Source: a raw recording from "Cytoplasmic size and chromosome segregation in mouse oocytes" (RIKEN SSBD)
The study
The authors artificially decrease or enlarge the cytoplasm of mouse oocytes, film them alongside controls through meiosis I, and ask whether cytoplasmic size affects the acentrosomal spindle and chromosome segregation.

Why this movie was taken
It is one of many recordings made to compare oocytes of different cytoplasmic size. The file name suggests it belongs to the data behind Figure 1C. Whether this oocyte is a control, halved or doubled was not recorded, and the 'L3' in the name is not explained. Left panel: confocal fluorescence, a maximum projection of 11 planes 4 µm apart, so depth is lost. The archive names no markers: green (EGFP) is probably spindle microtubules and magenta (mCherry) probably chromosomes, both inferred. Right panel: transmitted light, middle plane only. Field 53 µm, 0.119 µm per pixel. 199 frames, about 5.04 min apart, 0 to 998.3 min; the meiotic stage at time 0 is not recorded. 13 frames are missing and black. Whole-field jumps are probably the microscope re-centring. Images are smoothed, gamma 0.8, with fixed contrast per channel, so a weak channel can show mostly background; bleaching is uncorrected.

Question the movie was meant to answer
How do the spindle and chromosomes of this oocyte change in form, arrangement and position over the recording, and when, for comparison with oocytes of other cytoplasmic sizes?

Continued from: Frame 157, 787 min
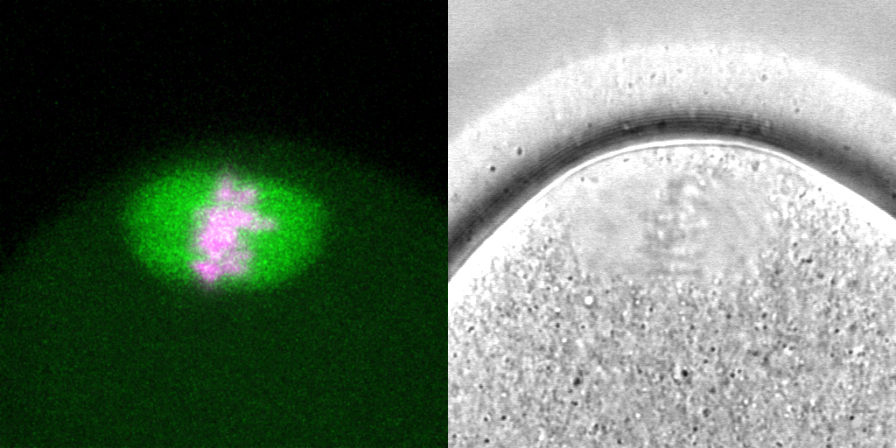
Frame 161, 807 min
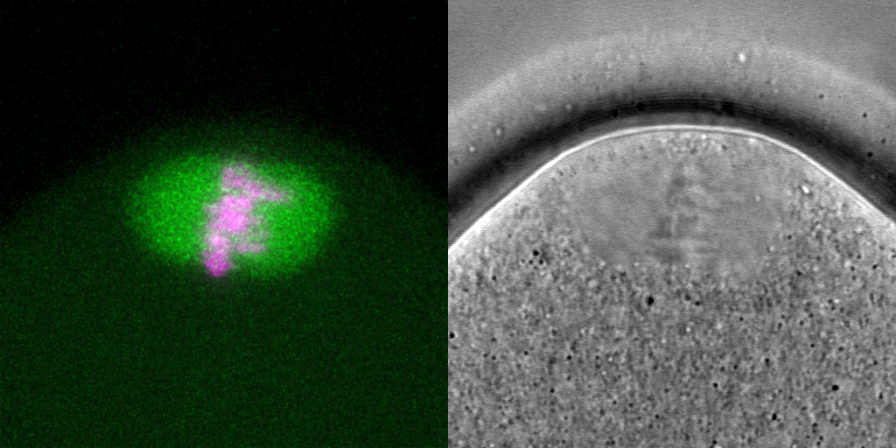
The spindle holds its bivalents in a near-metaphase band but still does not complete alignment or enter anaphase. The compact band at 792 min looks looser and more oblique at 797–802 min. By 807 min its core is about 5–6 µm deep, although the spindle remains about 24 by 15 µm. A few degrees of tilt could produce this brief change, so it is not clear evidence of further congression.

Drawn-out chromatin, probably one or more bivalents, reaches several micrometres beyond the band toward one pole throughout. It may be misaligned or under unequal kinetochore pull, but its identity is uncertain between frames. At the flank away from the cortex, a bivalent becomes a more distinct knob at the spindle edge from 797 min. Such outliers may keep the checkpoint active, though attachment is not visible here.

Homologues stay together roughly 12.5 h after probable envelope breakdown. The spindle remains roughly parallel to the cortex, its centre still about 10 µm away, so there is no sign of pole-led migration.

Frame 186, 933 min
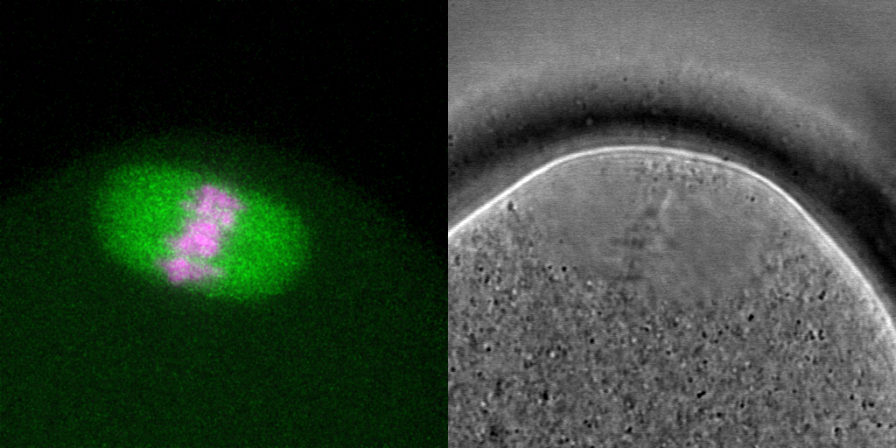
The spindle has drawn its bivalents into the tightest metaphase-like plate that has persisted in this recording, but it has not entered anaphase. Chromatin still extends toward one pole at 847–867 min, with the band about 8–9 µm deep. The knob that protruded at the flank away from the cortex until about 837 min is inside the microtubule signal by 862 min. By 892 min the polar extension is largely gone and the band is about 7 µm deep, which broadly holds at 913 and 933 min even as the spindle axis turns in the plane. Late congression of one or more lagging bivalents therefore looks likelier than viewing angle alone, although chromatin nearest the oocyte interior still splays slightly.

The spindle is now about 26 by 15 µm, with blunt ends. Homologues stay together about 14.5 h after probable envelope breakdown. The checkpoint may still be active, or APC/C activation may be slow; neither is visible.

From 892 to 933 min the axis turns about 10°, leaving one pole about 4 µm from the cortex and the other about 9 µm. It had a similar tilt at 857 min and lost it again, so this is more likely rocking or rotation than pole-led migration; the centre stays about 10–12 µm away.

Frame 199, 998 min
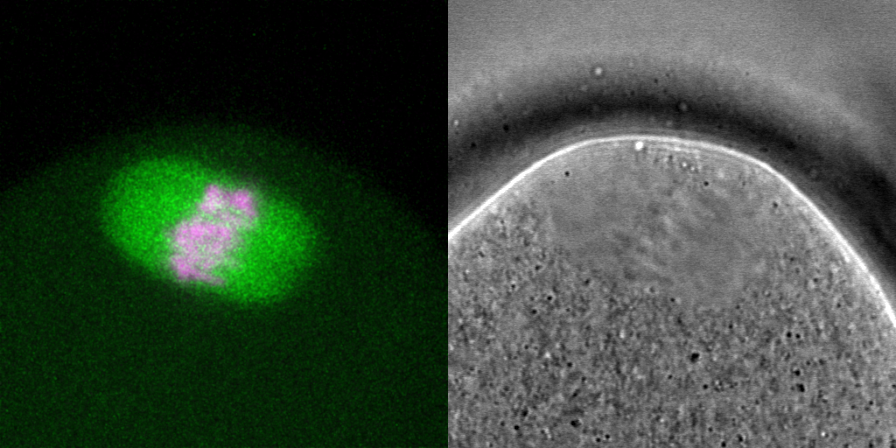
The oocyte reaches the end of the recording still in metaphase I, with its bivalents aligned only approximately and no anaphase or polar body. The plate keeps fluctuating rather than tightening: it is about 8–9 µm deep at 943–958 min, slightly narrower at 968 min apart from a thin strand reaching toward one pole, and about 9–10 µm at 993–998 min. Less dense and gapped by then, with many streaks along the spindle axis in transmitted light, it suggests bivalents under kinetochore tension in a tilted or slightly loosened plate. The spindle stays about 26 by 15 µm.

The poles are nearly level by 943 min and uneven again at 998 min, following shifts in the oocyte outline, which again looks like rocking rather than pole-led migration. The spindle centre remains 11–12 µm from the cortex.

Homologues are still together roughly 15.5 h after probable envelope breakdown. Two other oocytes of this data set separate theirs about 7–9 h after breakdown, so metaphase is clearly prolonged here. Persistent checkpoint activity is plausible, but weak APC/C activation or imaging stress could also hold metaphase, so this delay does not identify the size class.

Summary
This mouse oocyte left prophase I, built a bipolar spindle without centrosomes and slowly aligned its bivalents, but did not enter anaphase. The nucleus broke down between 66 and 71 min. A microtubule focus, probably an organising centre, joined the chromatin at about that time, and from 91 min microtubules massed among the condensed chromosomes, consistent with chromatin-driven nucleation known from other oocytes. The ball became a blunt barrel with a loose bivalent belt at 217–237 min. Until about 520 min the apparent form alternated between round and oblong, most likely because the spindle tilted, while some bivalents stayed at or beyond its surface. By 545 min the spindle was slimmer, and its bivalents later congressed into a near-metaphase band, most persistently at 892–933 min. Kinetochore tension and chromokinesins probably drove this. The plate was looser again by 998 min. Homologues stayed together and no polar body formed about 15.5 h after envelope breakdown. The spindle drew slowly nearer the visible cortex until about 545 min, then came no closer and never led with one pole.

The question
Partly answered. The spindle went from a ball (126 min) to a barrel of about 24 by 18 µm (237 min), then to about 25–26 by 15 µm (605–998 min). Bivalents went from scattered around the mass (106–207 min) to a loose belt (217–237, 494 min), then to a near-metaphase plate (696, 892–933 min) that loosened by 998 min. The chromatin came from over 25 µm to about 14 µm from the visible cortex between 55 and 106 min; the spindle centre then lay 16–17 µm away at 237 min, 9–10 µm at 545–605 min and 11–12 µm at the end. The slow approach is probably partial migration, but rotation could contribute to both. Tilt and the depth-losing projection blur alignment times, and the final outcome is missing. One oocyte of unknown size class, with its full outline out of view, cannot show an effect of cytoplasmic size.

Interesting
1. Metaphase I did not end within the recording, whereas two other oocytes of this set divided about 7–9 h after breakdown. Persistent checkpoint signalling from poorly attached bivalents is plausible; weak APC/C activation or imaging stress are alternatives. In oocytes with half the kinesin-5 gene dose, spindles elongate poorly, inner but not outer bivalents are stretched, and anaphase is delayed or blocked (PMC12457643); the stretched inner and ring-shaped outer bivalents here look similar, which does not prove the same cause. Test: image MAD2 and a securin or cyclin B1 reporter, inhibit MPS1, and compare non-imaged siblings.

2. Single bivalents lay outside the main microtubule signal for long periods (292, 459, 519 min), and none did after about 862 min. They could be late-captured bivalents on the spindle surface. Their protrusion is clear; their identity over time and attachment state are not. Test: track kinetochores in 3D with finer sections, and assay cold-stable microtubules.

3. The spindle slimmed from about 17 to 15 µm between 509 and 545 min, before the belt compacted. Microtubule bundling or pole focusing could compact the chromosome belt. Slimming is fairly likely, the link is a guess, and tilt affects length. Test: measure 3D spindle shape, and perturb bundling or pole-focusing factors such as HURP or NuMA.

